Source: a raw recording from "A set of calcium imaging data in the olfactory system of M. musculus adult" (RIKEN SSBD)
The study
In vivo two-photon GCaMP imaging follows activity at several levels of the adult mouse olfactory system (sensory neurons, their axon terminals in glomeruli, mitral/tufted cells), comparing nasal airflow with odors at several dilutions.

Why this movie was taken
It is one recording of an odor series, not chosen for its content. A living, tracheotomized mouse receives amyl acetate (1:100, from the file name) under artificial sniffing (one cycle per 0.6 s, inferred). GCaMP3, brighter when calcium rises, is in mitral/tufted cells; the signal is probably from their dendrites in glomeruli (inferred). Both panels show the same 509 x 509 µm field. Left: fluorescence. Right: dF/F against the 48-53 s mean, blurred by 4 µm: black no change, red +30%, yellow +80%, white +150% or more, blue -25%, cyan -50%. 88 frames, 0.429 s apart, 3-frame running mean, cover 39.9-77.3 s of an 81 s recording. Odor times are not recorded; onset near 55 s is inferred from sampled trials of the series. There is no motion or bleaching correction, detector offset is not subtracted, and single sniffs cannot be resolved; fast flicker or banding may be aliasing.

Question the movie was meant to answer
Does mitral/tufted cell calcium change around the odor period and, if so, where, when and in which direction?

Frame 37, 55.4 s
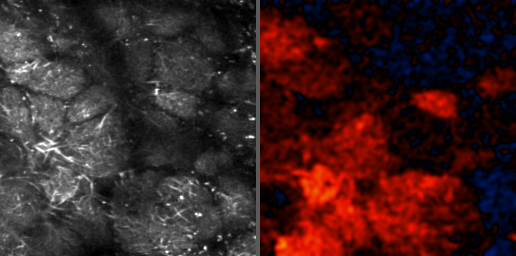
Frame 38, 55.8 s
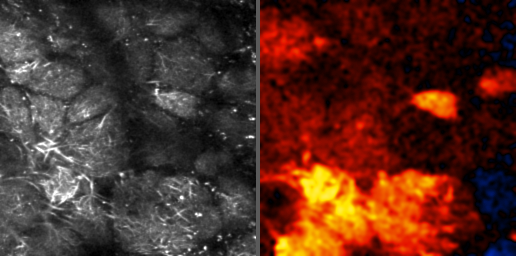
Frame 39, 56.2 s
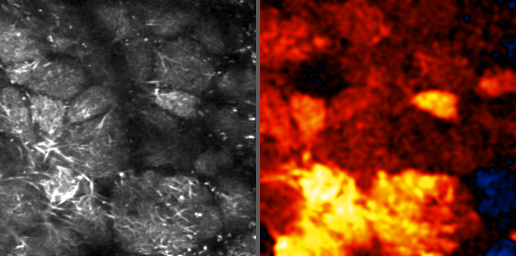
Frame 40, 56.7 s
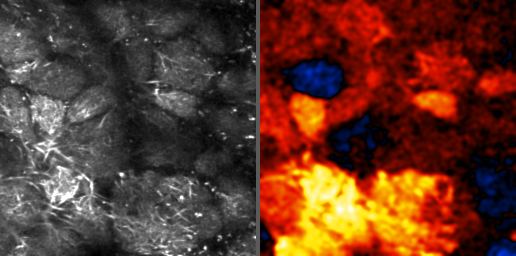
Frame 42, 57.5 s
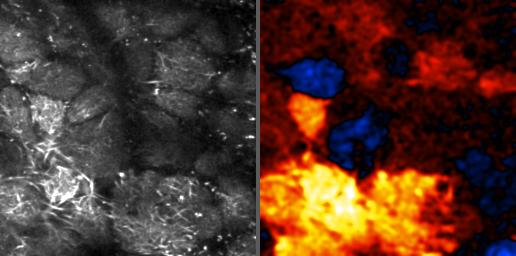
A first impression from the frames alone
One glomerulus is excited at both odor transitions and suppressed in between, as if tuned to a concentration window. Seen: mitral/tufted calcium rises at 55.4 s to about 55% on average, collapses by 57.5 s, stays about 10-13% below reference through the odor, rises again from 67.4 s to about 55% at 68.3 s, and is near reference by 70.0 s. On and off peaks are similar in size and each lasts about two to four scans. The summary says the onset, the switch and most of the pattern recur in two further trials. Inference: rebound need not give matching peaks. Another idea is that odor passes quickly through low concentrations while rising and falling. A sensitive glomerulus would then be driven only at low dose and be overridden at full dose by interneuron inhibition or by depolarization block of its sensory axons. Delayed sensory input, rebound firing or a pressure step at valve switching remain alternatives.

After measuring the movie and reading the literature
Glomerulus brightens at odor start and stop
In one living mouse, the output-cell dendrites of one olfactory glomerulus brightened briefly when an odor arrived and again when it left, and stayed slightly dimmer than at rest in between, in three of three trials at one dose; the cause is untested.

The tests that would name the cause could not be run: no weaker dose, blank valve switch, odor sensor or sensory-terminal movie was among the movies offered. What follows is one glomerulus in one mouse at one dose.

A glomerulus is where one type of olfactory sensory neuron meets mitral and tufted cell dendrites. In this one, dendritic calcium rises at odor onset, falls below rest through the odor, and rises again at offset, in 3 of 3 trials: 0.55/-0.10/0.48, 0.48/-0.10/0.42 and 0.46/-0.08/0.38 dF/F. The first mask was chosen by the pattern itself, so masks were drawn from each trial and tested on the other two: 6 of 6 held-out tests kept it, and the same glomerulus was the only large component. The plateau is 7-11% below rest whichever reference window is used. Shifts are 0.1 pixel or less and there is no focus jump. The surround shares a rise of 0.2-0.3 but not the dip. The three-frame mean widens the bursts, so their length is not known, but it cannot create two peaks or a dip.

The cause is untested. A fixed concentration window predicts mirror order: first to shut, last to reopen. One pair of glomeruli breaks this in 3 of 3 trials; a second pair does not, agreeing at the 30% level and tying at 50%. The window is therefore weakened by one of two pairs, not excluded. Simple rebound is also imperfect: of five suppressed regions only this one bursts strongly, and the most suppressed peaks at 0.03, but five is few. Release from network inhibition, my preferred reading, has evidence against it too: the off rise slightly precedes the half-fall of the strongly driven glomerulus, by 0.2-0.3 s, less than one scan, and published glutamate imaging ties M/T suppression to reduced input. A valve or airflow step remains open without blanks.

The source paper was not found with the tools, and the record has no text. The nearest paper opened reports that 28 of 500 M/T glomerular measurements had both on and off responses, not seen in input; another reports that nearly half of M/T glomeruli rise then fall with dose. What remains is suppression below rest between two near-matched bursts, repeated in three trials. The nearest paper's figure was not viewable and may show it. This is a clean case of a known kind with an untested explanation.

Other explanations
1. Fixed (instantaneous) concentration window, by inhibition or axon depolarization block: about 20%. For: matched peaks in 3 of 3. Mirror-order test is split. Against: the target shuts before the right-edge glomerulus (half-level 57.0-57.3 vs 58.0-58.8 s) yet reopens before it (67.7-67.8 vs 68.1-68.4 s), same order in 3 of 3 trials at 30, 50 and 70% levels. Not against: the large glomerulus above shuts later (58.2-58.4 s) and reopens first at the 30% level in 3 of 3 (67.3-67.4 vs 67.45-67.64 s), as a window predicts, but ties at 50% and is slightly later at 70%. So 1 of 2 pairs contradicts it. The test also assumes both members of a pair follow one concentration without delay. At onset the target leads the sustained glomerulus by about 0.3 s at half-rise, but not in the un-averaged traces of 2 of 3 trials (noisy).
2. Rebound after inhibition: about 20%. For: M/T rebound is cited in opened papers. Against: of 5 suppressed regions only the target has a large off peak (0.45); others reach 0.02-0.18, including the most suppressed (-0.159, off 0.03); rho=-0.1, n=5, underpowered. Cell-specific rebound is not excluded.
3. Airflow or pressure step at valve switching: about 12%. For: the surround rises 0.2-0.3 at both transitions in 3 of 3. Against: delays and shapes differ between glomeruli. No blank.
4. Motion, focus, averaging, saturation or display: under 3% for the pattern itself.

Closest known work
Nearest: PMC8474650 (opened passages): two-photon M/T glomeruli; 28/500 measurements had both an on and an off response, 2/500 off only, 9/500 suppressed; complex dynamics not seen in sensory input. Left as new: suppression below rest between two near-matched peaks; the text read does not state it, and its figure (Extended Data 3-1B,C) was not viewable and may show it.
PMC11908152 (opened passages): nearly half of M/T glomeruli rise then fall with dose, more so the sensitive ones; modelled with interglomerular inhibition; isoamyl acetate among odors. Same: the window idea. Differs: steady doses, awake mice, no offset burst in passages read.
PMC8059884 (opened passages): biphasic glutamate in 26/748 pairs; suppressed calcium goes with suppressed glutamate.
PMC6397952 (opened passages): M/T cells respond to concentration increments or decrements, each direction-selective.
PMC4219419 (opened passages): occasional mitral off responses, none in almost 1000 external tufted cell-odor pairs.
PMC3578271 (opened passages): offset responses to isoamyl acetate in juxtaglomerular cells.
PMC3610170 (opened passages): apparent offset responses from sniff bursts in awake mice; sniffing is artificial here.
PMC7198493 (opened passages): depolarization silencing in OMP-knockout sensory neurons; mechanism precedent only.
PMC8127944 (opened passages): cites tufted-cell rebound.
PMC8578712 (opened passages): blockers alter adaptation of glutamate input; no offset burst in passages read.
PMC6474342 (Economo 2016): not openable.

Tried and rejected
Disc-tile count of the full pattern over the field: 0 of 100, but no tile was centred on the target, so it missed the known case and does not count; the held-out masks were used instead. Target against the sustained glomerulus as a concentration proxy: strong hysteresis (target peak at proxy about 1.2-1.6 on rise, about 0 on fall at tau 0.3-0.6 s); not used as proof because the proxy saturates and GCaMP3 lags. Undoing the 3-frame mean amplifies noise; rough timing only. Suppression depth against off size: five regions, underpowered. Order test: first run on one pair, which went against the window; a second pair did not, so the claim was narrowed. Lower-edge order (right-edge glomerulus closes later at offset, so should open first): true in 3 of 3 at 30%, 1 of 3 at 50%, undecided. Searches found no paper with this exact pattern tied to dose.

